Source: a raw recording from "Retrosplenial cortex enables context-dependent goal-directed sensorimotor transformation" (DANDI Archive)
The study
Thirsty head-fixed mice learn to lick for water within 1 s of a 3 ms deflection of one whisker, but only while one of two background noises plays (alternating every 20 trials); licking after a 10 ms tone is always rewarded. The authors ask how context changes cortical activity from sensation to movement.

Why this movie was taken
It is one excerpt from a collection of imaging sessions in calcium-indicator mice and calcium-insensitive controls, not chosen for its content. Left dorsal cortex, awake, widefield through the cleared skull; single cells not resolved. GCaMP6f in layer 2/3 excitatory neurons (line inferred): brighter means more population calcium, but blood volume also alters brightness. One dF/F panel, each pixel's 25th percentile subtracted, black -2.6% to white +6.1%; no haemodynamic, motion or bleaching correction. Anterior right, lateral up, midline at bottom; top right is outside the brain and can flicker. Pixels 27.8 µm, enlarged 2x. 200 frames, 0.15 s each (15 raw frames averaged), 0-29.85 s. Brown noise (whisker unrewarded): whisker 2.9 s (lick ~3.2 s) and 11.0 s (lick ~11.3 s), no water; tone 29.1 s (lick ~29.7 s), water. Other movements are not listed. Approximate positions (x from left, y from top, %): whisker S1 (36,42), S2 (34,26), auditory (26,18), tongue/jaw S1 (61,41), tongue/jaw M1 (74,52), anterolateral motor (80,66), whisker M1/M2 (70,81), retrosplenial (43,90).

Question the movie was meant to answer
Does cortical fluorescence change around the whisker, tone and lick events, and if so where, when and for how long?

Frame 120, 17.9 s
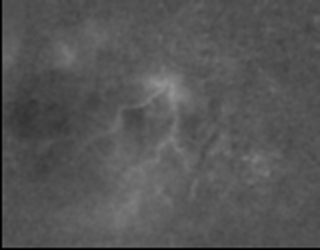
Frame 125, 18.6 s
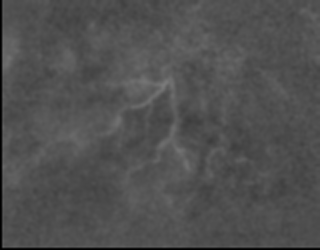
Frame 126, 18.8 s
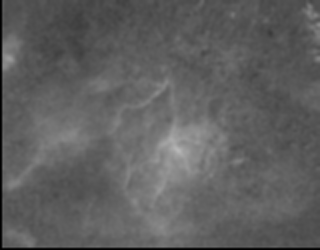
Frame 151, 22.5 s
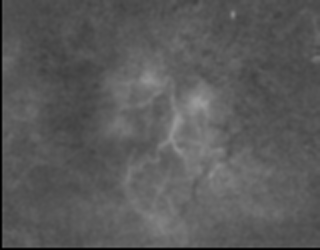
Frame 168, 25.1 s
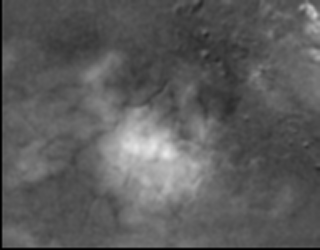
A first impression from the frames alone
After the unlisted movement at 18.8 s the brain seems to stay in a lick-like displaced position for about 5 s, suggesting a held posture. Seen: a small bright point near the lateral frontal edge, present at both listed licks (3.1-3.3 and 11.8 s), is absent at 18.6 s. It is present in every sampled panel from 19.5 to 23.9 s, faint at 18.8 s, absent in panels from 24.6 to 28.9 s, and back at 29.3-29.9 s. A looping medial vessel outline, also seen at 3.1 s and 18.8 s, is traceable on and off through 20.4-23.9 s. At the listed licks the point is gone within about 1 s. Inference: this episode left the brain shifted, through a sustained posture, muscle tone, intracranial pressure or incomplete mechanical return. The bright vessel outlines at 21-24 s, which the notes read as a return to resting blood contrast, may then be partly positional. The 23.9 s movement would start from a different brain position and end that state.

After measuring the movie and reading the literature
One edge mark stays bright after a movement
After one unlisted movement, a tiny mark at the edge of the image stayed bright for about 5 s, and a few other places kept a weak trace of the pattern seen during licks, but the brain image did not stay shifted as far as in a lick, and why the mark stayed on is untested.

The decisive test, registering raw frames against face video, could not be run, and a field-wide test came out against a shift special to this period. What follows is limited to that.

The observation stands as one event in one movie. A tiny mark at the lateral frontal edge lights with each movement episode and goes out within a second after the two whisker-licks. After the unlisted movement at 18.8 s it stays on in every frame through the next movement at 23.85 s, flickers at 24.3 s and is gone by 24.75 s. Its level in the hold is flat, at about two thirds of its lick value, with a fixed centre.

The brain did not stay displaced as in a lick. Beside the mark, regions kept 0.06-0.31 of the lick templates, or 0.18-0.48 at the foot of the medial loop. A dark edge spot, the left edge and the loop foot exceed all seven movement-free windows with all four templates. The frontal edge does so with only two of four, and the right corner with none. Over 80 tiles, 32 exceed every window in the hold, but 27 do at 0-2.85 s, when the mark is off. Small offsets thus come and go without the mark. The mark is also nearly off at moments of large lick-like displacement (3.6 and 24.75 s), and a model of its surroundings predicts under a third of its level. It acts like a switch rather than a ruler. That it is debris or a glint is inference.

The large vessels brightening at 21-24 s are not explained by position: the trunk recovers while the mark is flat, as after both licks. The loop foot and left-edge vessel could still be partly positional, or blood.

No other movie shows such a hold under one fixed rule: 0 of 5. Edge features that I first read as repeats in the two GFP mice do not pass it.

Processing cannot easily create the timing. The subtracted 25th percentile is constant for each pixel, so it cannot make a step, and the mark is not saturated. However, averaging 15 raw frames could turn fast flicker into a flat partial level, dF/F magnifies tiny changes at dim edges, the clip has no motion correction, and a 30 s excerpt cannot say how common this is.

That licking moves the brain and alters fluorescence is known (PMC12119086; PMC7318612). The source paper, where read, does not mention such a hold. What remains is one held edge mark, probably a movement artefact; posture, tone, pressure and mount return are all untested.

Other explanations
1. Speck only, switched by one movement and reset by the next (debris, hair, droplet or glint), no retained shift: about 35%. For: it is nearly on/off and hysteretic (5 at 3.60 s and 1 at 24.75 s while the lick projection is 0.64 and 0.87, but 36 at projection 0.19); an edge model with cross-validated R2 about 0.8 predicts about 11 in the hold; the field-wide test is not specific. Against: dark spot, left edge, loop foot. The dark spot could also be a second switching particle.
2. Blood volume giving the left-edge, loop and centre residues: about 12%. For: left edge decays 0.19 to 0.11, loop and left edge are vessels. Against: the dark spot is flat and near the brain edge.
3. Full lick-like displacement held 5 s: about 3%. Against: 0.06-0.31 of the lick templates everywhere measured beside the speck except the loop foot (0.18-0.48).
4. Continuous licking: under 5%. Against: speck sd 1.5-1.8 in the hold, 1.4-1.9 at rest; no frame-difference rise for 4.5 s. Flicker faster than 0.15 s would be averaged out, so not fully excluded.
5. Bright large vessels at 21-24 s partly positional: not supported for the trunk, which recovers from -2.7 to 9.8 in 1.8 s while the speck is flat, as after both licks; open for loop foot and left-edge vessel.

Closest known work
Nearest opened: PMC12119086 (passages). It says many body movements move the brain relative to the skull, with locomotion onset, chewing and licking the strongest drivers, and uses GFP to show non-calcium signals. Same: movement-driven, non-calcium image change. Differs: no several-second hold after a movement in the passages read; x/y is registered there. PMC7318612 (passages): licking and locomotion movements, including micrometre z shifts, change two-photon fluorescence. Same: displacement artefact. Differs: synapses, z axis. PMC8608657 and PMC11177117 seen as search abstracts only. What is left as new: one 5 s hold of one edge mark in one clip, of technical interest only.

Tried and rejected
Speck as a displacement gauge: rejected, not single-valued. Whole-frame lick-map correlation: mixed with slow vessel contrast. Field-wide residual: tested with 80 tiles, not specific. My first matched-control comparison left out 0-2.85 s, which weakens it; its right-corner control after lick 1 (0.14 +/- 0.10) also exceeded the hold (0.08-0.09), and its left-rim residue (0.10-0.19) is within the spread of the quiet periods (sd 0.10-0.12). Two-of-five repeat by eye: withdrawn. Quiet-interval rms across movies: its 12.4-23.8 s interval merges rest and hold, not used. Subpixel registration of raw 10 ms frames against face video, the decisive test, cannot be run here.

